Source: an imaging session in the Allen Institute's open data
# VIP cells in their first hour with new pictures: a fading visual response and a ramp that comes and goes

VIP interneurons in mouse visual cortex are known to behave in two ways. New pictures excite them. Familiar pictures suppress them, and their activity climbs through the blank gaps instead. In this patch of primary visual cortex, on the day a mouse first met eight new pictures, both patterns were present at once, mostly in different cells.

The two patterns then took different courses. The response to pictures lost three quarters of its size within the hour. The climb in the gaps was there early, vanished for about 13 minutes, and was strongest after the mouse had given up the task. And although these cells are known for following arousal, the pupil said little about them once the mouse was running. Their activity even halved for several minutes around a spell of very wide pupil.

## The circuit and the experiment

VIP cells, named for the vasoactive intestinal peptide they make, are inhibitory neurons that mainly inhibit other inhibitory neurons. Their chief targets are somatostatin cells, which restrain the excitatory pyramidal cells and also inhibit VIP cells in return. Active VIP cells can therefore release a brake on the local circuit. They are driven by local excitation, by other cortical areas and by acetylcholine, which rises with locomotion (Fu et al., 2014, Cell; qualified by Pakan et al., 2016, eLife). All this comes from other work. Only VIP cells were observed here.

Eighteen of them were followed by two-photon imaging of the calcium indicator GCaMP6f, 175 µm deep in layer 2/3, in a field about 350 by 400 µm. The mouse, an adult female, was free to run on a disc. A picture appeared for 250 ms every 750 ms, with grey in between, and licking within 750 ms of a change of picture earned water. On 161 occasions a picture was omitted. The mouse knew the task and had met omissions before. Five minutes of grey screen came before and after the hour-long task, and a repeated 30-second film ended the session.

For 50 minutes the mouse worked, detecting 110 of 159 changes (69%) and licking at 4 of 24 sham changes, though it often licked prematurely. It then ignored all 58 remaining changes while continuing to run.

Activity, with the surrounding glow removed, is given as a percentage of each cell's resting fluorescence. That resting level includes a large background, so the percentages understate the true changes, most of all in dim cells. A faint leak of screen light confirmed that stimulus and imaging times agreed within one 32 ms frame.

## Picture cells and gap cells

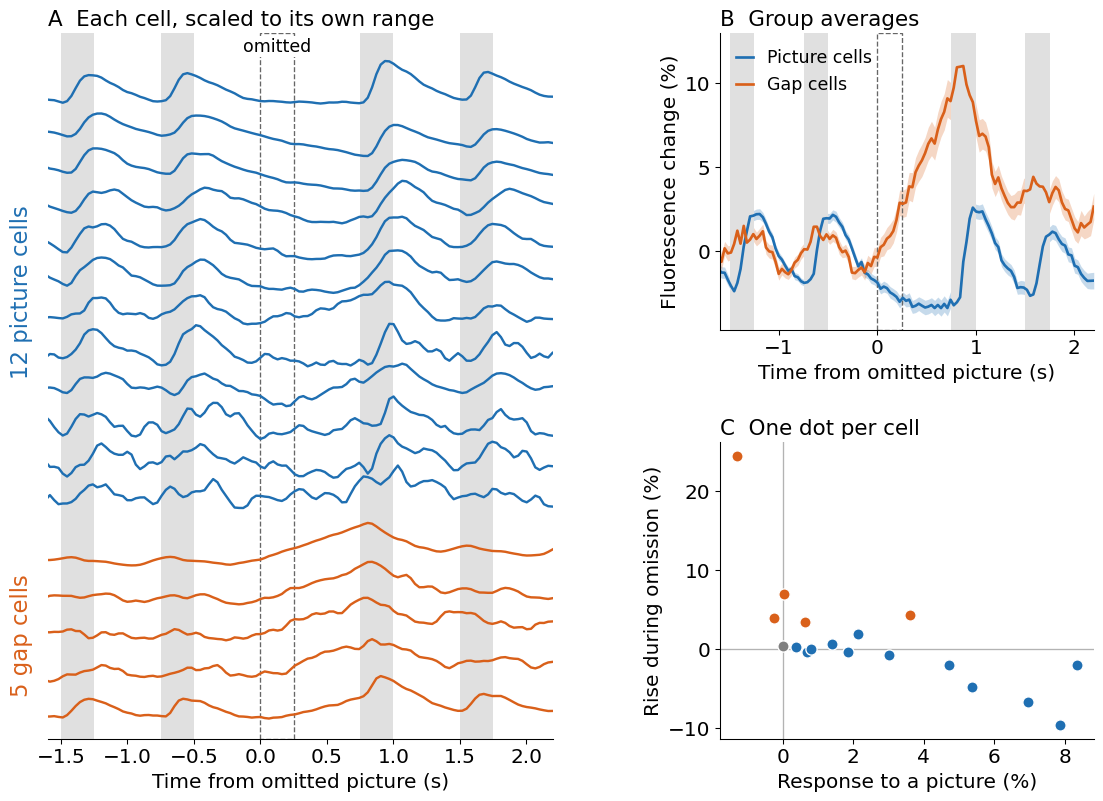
*Average activity around 161 omissions. Grey bars are pictures and the dashed box is the missing one. The grey dot is the one unresponsive cell.*

**1. Twelve cells followed the pictures and five filled the gaps.** The twelve "picture cells" rose by 3.6% on average at each repeated picture, ranging from 0.4 to 8%. They reached half their peak 115 to 185 ms after it appeared, typically peaked near 290 ms, and subsided in the grey. Their tuning was broad: a typical cell gave more than half its best response to four or five of the eight pictures. Even so, the population carried enough detail during running to identify the picture on 35% of held-out flashes, against a chance level of 12.5%.

The five "gap cells" climbed by 8.7% during an omission (95% interval 6.3 to 11.0). One rose by 25% and the others by 3 to 7%, and each did so in two separate halves of the trials. The ramp was just as large without licking, running speed hardly changed during it, and the surrounding tissue brightened by only 0.3%. Its size did not depend detectably on which picture was missing.

The division was not absolute. Two gap cells also responded to pictures overall, and two picture cells developed a climb late in the hour. The groups may be the ends of a continuum. Nearly all cells moved towards its ramping end with time, but they kept their order: ramp sizes across cells correlated at 0.85 between the first and second half hours.

The ramp's timing hints at its cause. It began about 0.2 s before the picture was due, as it did in ordinary gaps. When nothing appeared it ran on, and it turned down about 120 ms after the next picture arrived. No detection of an error is needed to explain this. A steady excitatory drive, interrupted by inhibition at each picture, would do, with somatostatin cells one candidate for the source of the inhibition. Picture cells would then be the VIP cells in which visual excitation outweighs that inhibition. Garrett et al. (2020, eLife) described picture-driven and ramping activity as typical of novel and familiar sessions respectively. Here more than a quarter of the cells showed the ramp on the very first day.

## Two different courses through the hour

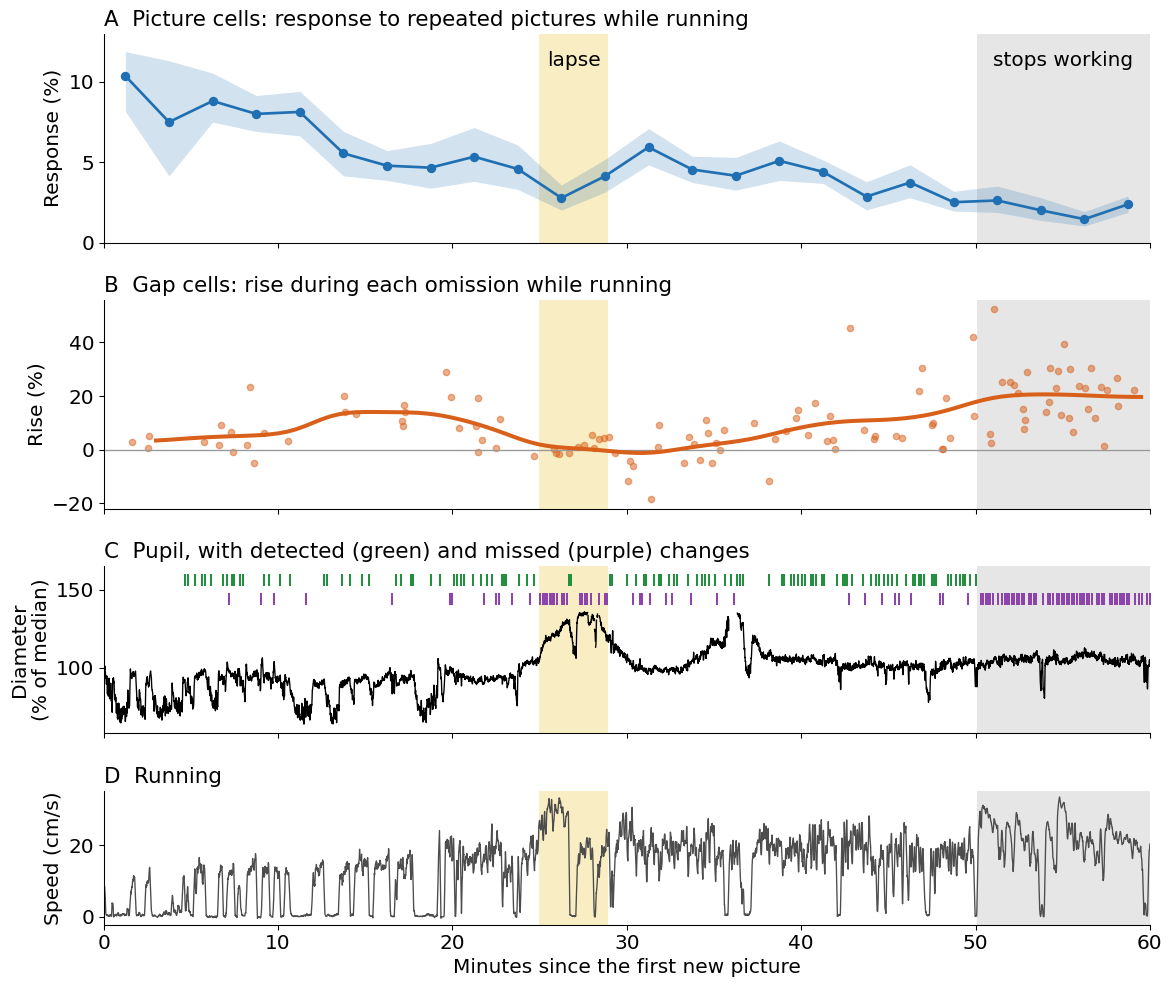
*Neural responses during running, above the pupil, performance and speed. Yellow marks a four-minute lapse; grey marks the period after the last reward.*

**2. The picture response fell by 75%.** During running, picture cells responded by 8.6% in the first ten minutes and 2.1% in the last ten. All twelve declined, nine of them clearly so on their own, and the median cell lost about two thirds. The group's response fell for all eight pictures.

The decline did not wait for the mouse to lose interest. The response was already down to 3.4% in minutes 40 to 50, while the mouse was still working well, and it took no further step down when licking stopped. At matched running speeds it fell from 9.0% to 1.6%. Longer running bouts late in the session explain only part of it, because responses in the first 30 seconds of a bout also fell, from 8.7% to 3.6%.

Nor had the cells simply faded from view, although the field drifted about 12 µm sideways and any drift in depth is unknown. Their resting brightness did not fall as a group. Their activity during running in front of a grey screen was 14.6% above rest before the task and 14.8% after it. What weakened was specifically their response to the pictures.

The likely explanation is that novelty was wearing off, as each picture was shown some 500 to 700 times. Excitation onto these cells may have weakened, or picture-driven inhibition may have grown. With no familiar pictures for comparison, however, learning cannot be separated from slow adaptation or from gradually declining thirst.

**3. The ramp switched off and on.** If familiarity simply turned one pattern into the other, the ramp should have grown as the picture response shrank. It did end higher, but the path was uneven. During running it averaged 8.8% in the first 24 minutes, 0.2% from minute 24 to 37, 10.7% from minute 37 to 50, and 20.4% in the last ten minutes. Each period held about 30 omissions. The strongest cell supplies over half of the larger averages, but the other four together took the same course, at 5, 1, 6 and 10%. Four of the five cells lost their ramp in the middle period, and a trough that deep is unlikely to arise anywhere in the hour by chance (p < 0.001).

All five cells ramped clearly after the mouse had stopped working, so the ramp does not require an animal that is trying to earn water. It seems instead to depend on a slowly changing state. The silent period coincided with two large, slow dilations of the pupil, although the ramp also stayed away between them, when the pupil was back to normal. A neuromodulator that shifts the balance of excitation and inhibition for minutes at a time would fit, but that is a guess.

**4. VIP activity halved around a lapse, falling before the pupil grew wide.** From minute 25 to 29 the pupil was about 30% wider than in comparison periods shortly before and after. Running was faster, at 23 against 18 to 19 cm/s, and the mouse detected only 2 of 21 changes, against 21 of 32. Mean VIP activity during running was 17.5% above rest in the earlier period, 9.0% during this lapse and 18.2% afterwards. Picture cells also stopped distinguishing changes from repeats. They responded to a change by 3.2% and to a repeat by 3.1%, whereas changes evoked 9% before the lapse and 13% after it.

Mice are known to perform best at intermediate pupil sizes (Hulsey et al., 2024, Cell Reports), and the lapse fits that. But excess arousal, as the pupil reports it, explains the cells poorly. Their activity was already down to about 7% in the minute and a half before the lapse, when the pupil had only begun to widen, and it had recovered to 12% when the pupil was widest. In the second dilation, near minute 36, it fell almost as far as in the lapse, to about 11%, yet the mouse detected 7 of 9 changes. In the last quarter of an hour it settled at 10% with an ordinary pupil. Low VIP activity thus needed no wide pupil and did not by itself make the mouse miss. A slow change of state that quietens these cells first and widens the pupil later would fit, but that guess rests on two episodes picked out after the fact.

Once the mouse was running, the pupil was a poor guide to these cells. Its diameter correlated with their mean activity at 0.65 in the first 20 minutes, when the mouse alternated between rest and running, but at only 0.2 within the running bouts. From minute 25 onward, when the mouse ran nearly all the time, the correlation was zero.

## Running, changes and reward

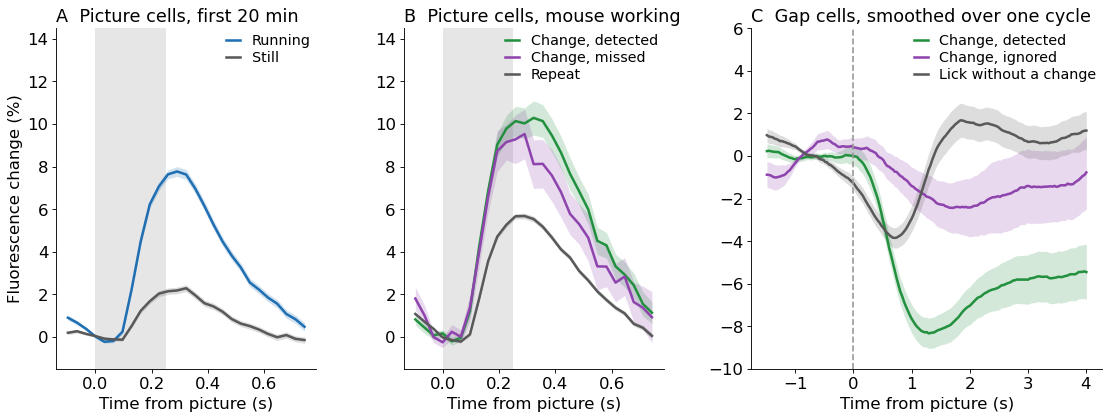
*Responses by behaviour, with standard errors. Panel B shows running trials, leaving out the lapse; "missed" includes licks that came too late. In C, "ignored" means no licking and uninterrupted running.*

**5. Running multiplied the visual response more than threefold.** In the first 20 minutes, picture cells responded by 6.8% during running and 1.9% at rest. All twelve showed the effect, and it remained when the mouse was not licking. The ramp depended on running too, averaging 10.3% against 2.3% over the session.

Arousal without movement did part of the job. At matched, fairly wide pupil sizes the picture response was 3.4% at rest and 6.5% during running. In the first 20 minutes, running and pupil size each predicted about 40% of the variation in picture-cell activity in held-out periods. Over the whole hour running predicted about 20% and the pupil less than half as much. Sideways movement of the brain added almost nothing once running was known.

Activity built up gradually. Across some 30 starts from rest, both groups reached half their rise roughly half a second to a second after running speed and pupil did. Some of that delay belongs to the indicator, but it would suit a modulatory input such as acetylcholine, which would bring the cells close enough to threshold for visual input to make them fire. Picture cells also rose by 3.6% after 32 rapid eye movements made during running, while gap cells did not respond reliably. The mouse tended to speed up at those moments, so the trigger could have been visual or motor.

**6. A change nearly doubled the picture response, even after the mouse stopped reporting it.** While the mouse was working, picture cells responded to a change by 8.5%, against 4.6% for nearby repeats of the same picture. After it quit, the figures were 3.4% and 2.0%, and the extra response was gone by the very next flash. The proportional boost thus survived the hour (1.9-fold, then 1.7-fold) even as the response itself shrank. This suggests two separate processes: a fast adaptation to the current picture, perhaps inherited from excitatory neighbours, and a slow loss of gain for all the pictures.

Detected changes evoked more than missed ones, 9.5% against 6.3%, but most of that difference came from the lapse. Outside it the values were 9.6% and 8.5%, and were not distinguishable. That says little about the decision, however, because nearly two thirds of those misses drew a lick that merely came too late. The better evidence that the boost needs no report is that it outlasted the licking.

Gap cells moved the other way. One to two seconds after a detected change they had lost 44% of their activity above rest, and they took several seconds to recover. Much of this probably reflects the mouse stopping to drink. A mistaken lick, with its brief slowing, caused only a brief dip. But changes ignored at full stride still caused a dip about a third as large as detected ones, and ordinary repeats caused none, so the change itself seems to contribute. Reward recruits VIP cells across the cortex during the learning of an auditory task (Szadai et al., 2022, eLife). In this trained mouse both groups fell just after reward, so any such signal was smaller than the effect of stopping.

## When the pictures stop, and what neighbours share

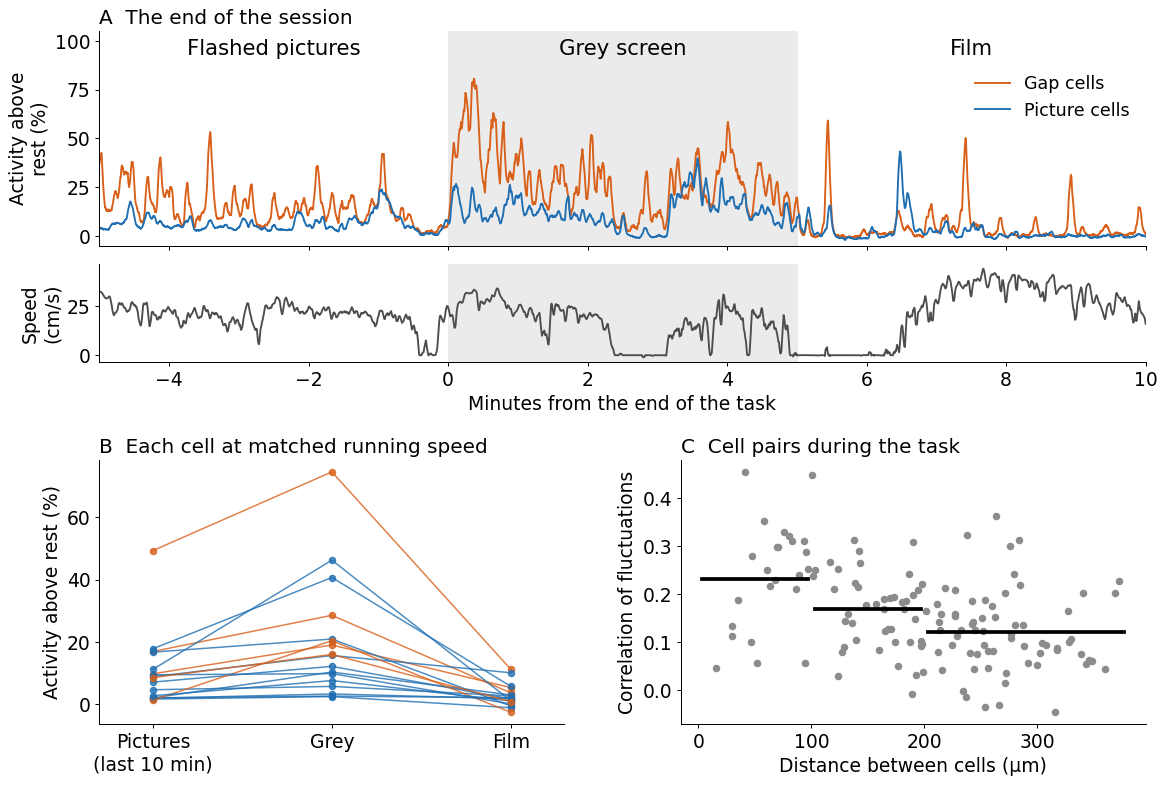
*The end of the task, the grey screen and the film (A, B). Shared fluctuations against distance, with means in black (C).*

**7. By the end, a blank screen sustained more activity than pictures or a film.** When the flashes ended, the gap cells treated it as an omission that never finished. They climbed from about 5% above rest to 20% in the second second, and averaged 47% between three and ten seconds. Picture cells stayed flat for about two seconds and then rose as well, from 6% to 24%. Speed was similar just before and after, although the mouse had resumed running only ten seconds earlier and the gap cells started unusually low.

The difference lasted. At matched speeds, the 17 responsive cells averaged 10% above rest during the last ten minutes of pictures, 20% on the grey screen and 3% during the film. Every one of them was most active on grey. After a still first 90 seconds, the film drew the fastest sustained running of the session, about 30 cm/s, yet it left most cells nearly silent. There was one repeatable exception. On six of the seven showings during which the mouse ran, gap-cell activity peaked 24 seconds in, during the film's dimmest stretch as judged from the light leak. Two of the five cells carried almost all of this burst.

For picture cells this was a reversal. In the first ten minutes of the task they had been more active with pictures than on the preceding grey, about 25% against 16% at matched speeds. By the end, even cells that each flash still excited seemed to be held down by ongoing stimulation. This agrees with the finding that high contrast suppresses VIP cells in this area and that they complement somatostatin cells (Millman et al., 2020, eLife). Running supplies a drive, and the visual scene appears to decide how much of it is expressed. Each block occurred only once in this sequence, so an effect of order cannot be excluded.

**8. Nearby cells shared more of their fluctuations.** Beyond what pictures, running and pupil explained, fluctuations over a few seconds correlated at 0.23 for cells within 100 µm of each other, 0.17 at 100 to 200 µm, and 0.12 farther apart. The gradient was stronger than shuffled positions produced (p < 0.001). It held in both halves of the task and among picture cells alone. Light spilling between neighbours is an unlikely cause, since the four closest pairs correlated at only 0.12. Gap cells were scattered across the field and formed no cluster.

VIP cells thus appear to combine a widespread state signal with input that varies over one or two hundred micrometres. Shared pyramidal neighbours or connections among the VIP cells could supply the local part. If so, the brake could be released more in one small patch of cortex than in the next.

## What this suggests

In this one mouse, VIP activity reflected at least three influences: a drive that came with running, a brief visual excitation that faded over the hour, and a suppression by a busy screen that became plain once that excitation had faded. Different mixtures of these could produce both picture cells and gap cells. Molecular subtypes of cortical interneurons differ in how they follow brain state (Bugeon et al., 2022, Nature), but whether these two groups are subtypes is unknown.

The session also shows that the first day with new pictures is not a single condition for this circuit. In its first ten minutes the cells looked much like published VIP cells facing novel pictures. In its last ten they had moved towards the familiar pattern, although most were still excited by each flash and the mouse had by then stopped working.

